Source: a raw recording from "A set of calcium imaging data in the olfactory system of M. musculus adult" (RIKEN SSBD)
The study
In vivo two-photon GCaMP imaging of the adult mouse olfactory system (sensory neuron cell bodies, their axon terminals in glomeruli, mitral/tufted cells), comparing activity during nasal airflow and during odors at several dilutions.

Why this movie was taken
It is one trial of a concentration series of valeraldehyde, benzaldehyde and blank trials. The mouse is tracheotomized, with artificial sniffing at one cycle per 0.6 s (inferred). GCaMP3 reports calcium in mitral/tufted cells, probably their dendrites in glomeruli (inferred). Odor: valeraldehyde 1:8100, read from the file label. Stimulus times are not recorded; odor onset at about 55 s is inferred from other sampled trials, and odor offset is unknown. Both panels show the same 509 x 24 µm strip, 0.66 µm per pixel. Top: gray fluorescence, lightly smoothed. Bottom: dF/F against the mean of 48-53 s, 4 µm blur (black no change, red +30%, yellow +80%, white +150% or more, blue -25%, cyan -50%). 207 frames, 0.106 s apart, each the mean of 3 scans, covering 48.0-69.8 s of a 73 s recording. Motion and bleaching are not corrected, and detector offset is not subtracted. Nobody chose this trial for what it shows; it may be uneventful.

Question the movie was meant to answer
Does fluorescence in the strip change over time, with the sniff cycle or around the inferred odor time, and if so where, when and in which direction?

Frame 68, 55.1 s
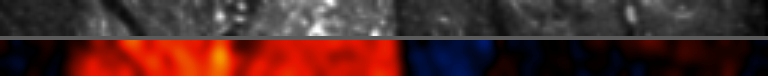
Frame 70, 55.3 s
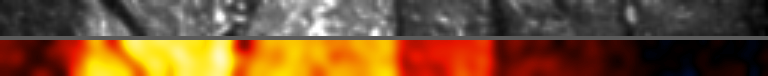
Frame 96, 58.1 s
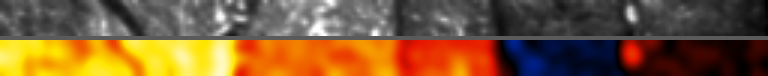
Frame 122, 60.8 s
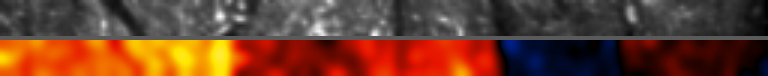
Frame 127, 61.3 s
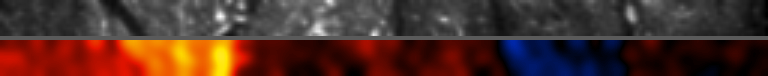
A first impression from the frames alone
Enlarged sniff response seconds after the odor plateau has drained. Seen: before odor this tuft swings only about 2-4% with each sniff. At 66-68 s, some 5-7 s after the inferred offset, it still swings from about baseline to 10-12%, and its edge from about 5 to 20-24%. Its trough has by then reached its mean, so this is a larger rhythm rather than a raised level alone. By 69.8 s it is within a few percent of its mean. Inference: valeraldehyde held in mucus or tubing may be re-inhaled in small doses, or the glomerulus may be sensitised to airflow.

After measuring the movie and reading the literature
Sniff rhythm stays enlarged seconds after odor
In one small region of one mouse's olfactory bulb, the calcium pulse at each artificial sniff stayed two to four times its pre-odor size five to seven seconds after the odor response began to collapse in 3 of 4 odor trials, most simply a fading aftereffect of the odor whose cause was not tested.

The cause could not be tested: no odor-sensor trace, no airflow pause, no known odor offset, and the file called blank is itself active (its bright glomerulus loses its rhythm, drops and rebounds). The data are one mouse, one tuft, one trial per condition.

The observation stands. Before valeraldehyde 1:8100 the tuft swings 4.3% per sniff; 11 of 11 cycles lie between 3.7 and 6.1%. At 66-68 s, 3 of 3 cycles lie between 10.3 and 12.5% (ratio 2.6, interval 2.1-3.3), and at 67.8-69.8 s, 3 of 3 lie between 7.5 and 8.6%. The edge behaves alike, from a larger start (8.4%). Gray and color panels agree. Motion is negligible, and averaging three scans damps all cycles equally, so processing is unlikely to have made it.

It occurs in 3 of 4 odor trials: also valeraldehyde 1:2700 (3.9) and benzaldehyde 1:300 (2.5). It is absent after benzaldehyde 1:8100 (0.86), despite a strong response, and in the blank the ratio is 1.27, then 1.00.

The reader's argument that this is more than a raised level is only partly secure. At 66-68 s the mean is still 5% up; it has recovered only in the last two seconds and in 1 of 3 enlarged trials. Across all regions and trials, 12 of 13 with an enlarged rhythm still have a raised mean. That is what slow clearance of odor predicts, and partly what a nonlinear indicator predicts: a power law anchored outside the tail accounts for valeraldehyde 1:2700 but not for the last cycles here (3.7% against 7.5%).

Phase speaks the other way. During odor the tuft's rhythm runs about 50 degrees (80 ms) early. After odor it is back at pre-odor phase in 2 of 3 enlarged trials, and here the added swing itself has pre-odor phase. That favors an enlarged airflow response. But benzaldehyde 1:300 keeps its odor phase, the valeraldehyde 1:2700 edge keeps part of it, and weak odor may act later in each sniff. The phase result survives changes of assumed period only relative to a reference region.

I put odor clearance at about 53%, gain change 23%, indicator nonlinearity 17%. If display scale is shared, the late swing only equals the blank trial's pre-odor swing, so its size is not exceptional. The first reader named both leading causes; these movies cannot choose. Incomplete clearance after artificial inhalation is already noted in PMC6597857; what is left is the size and phase of the tail, sniff by sniff. The likely source paper could not be read.

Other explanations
1) Raised gain of the airflow response (disinhibition, depolarization, facilitation), about 23%. For: tuft phase at 66-68 s is within 5 deg of pre-odor in 2 of 3 enlarged trials, and in 1 of 3 the mean has recovered with ratio 1.73. Against: 1 of 3 (Bz 1:300) keeps odor phase; the Val 1:2700 edge keeps a residual vector at -26±13 deg at 66-68 s; Bz 1:8100 gave a strong response with no enlargement; 12 of 13 enlarged regions have raised means; activated regions whose mean fell below baseline mostly swing less.
2) Indicator nonlinearity, about 17%. A power law anchored on pre-odor and plateau (exponent 0.6) predicts 13.1, 8.8, 3.7% against 13.9, 11.5, 7.5% observed; in Val 1:2700 exponent 0.4 predicts 25.3, 17.7, 14.9 against 24.0, 16.9, 13.2, so there it needs no gain change. Falling background (neighbors -5 to -13%) could hide residual elevation.
3) Unusually small pre-odor rhythm, about 5% alone. Assuming one display scale for all files, the swing goes from 0.0101 to 0.0226 units; the blank's pre-odor swing was 0.0204.
4) Imaging, averaging or display artefact, about 2%. Averaging 3 scans damps the rhythm equally before and after; about 5.7 frames per cycle resolves it; gray and color panels agree; motion is negligible. The excerpt ends at 69.8 s, so the end of the tail is not seen.

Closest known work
Nearest: PMC6597857 (opened, passages): artificial inhalation and two-photon imaging of mitral/tufted cells; small transients right after odor 'likely reflect incomplete clearance of odorants' from in front of or inside the nose. Same: inhalation-linked response after odor. Differs: inhalation at 0.25 Hz; passages read do not measure size or phase of the tail. Left as new: only the sniff-by-sniff size and phase of the fading tail.
PMC13066794 (opened, passages): mouse glomerular activity patterns persist for seconds after odor, with OFF responses anticorrelated with ON. Same: post-odor aftereffect. Differs: population patterns, not sniff-locked size; this tuft is not inverted.
PMC7378796 (opened, passages): sniff-locking in GCaMP6f without odor, partly mechanosensory. Differs: passages read do not address post-odor change.
PMC3610170 (opened, passages): apparent offset responses can follow sniff bursts in awake mice. Differs: pacing here is external.
PMC5719977 (opened; only a reference-list passage returned): history-dependent mitral cell responses; abstract only used.

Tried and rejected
Percentages straight from gray levels were rejected because the gray panel has a black offset; its ratios are valid and agree. An apparent 20-25 deg post-odor phase advance in nearly every region came from a period of 0.5995 instead of 0.5985 s. Phase depends on the period chosen: from 0.5975 to 0.5995 s the tuft's shift at 66-68 s in this movie runs from +21 to -11 deg, but reference region right2 moves with it (+13 to -18), so tuft minus reference stays at about +7 deg; in Val 1:2700 it is about 0, and Bz 1:300 stays negative throughout. A check crashed on an empty region after printing main-movie values; rerun in a check, whose bracketed numbers are phase then error. Other movies were aligned by 0, -5, -11 and -6 px.

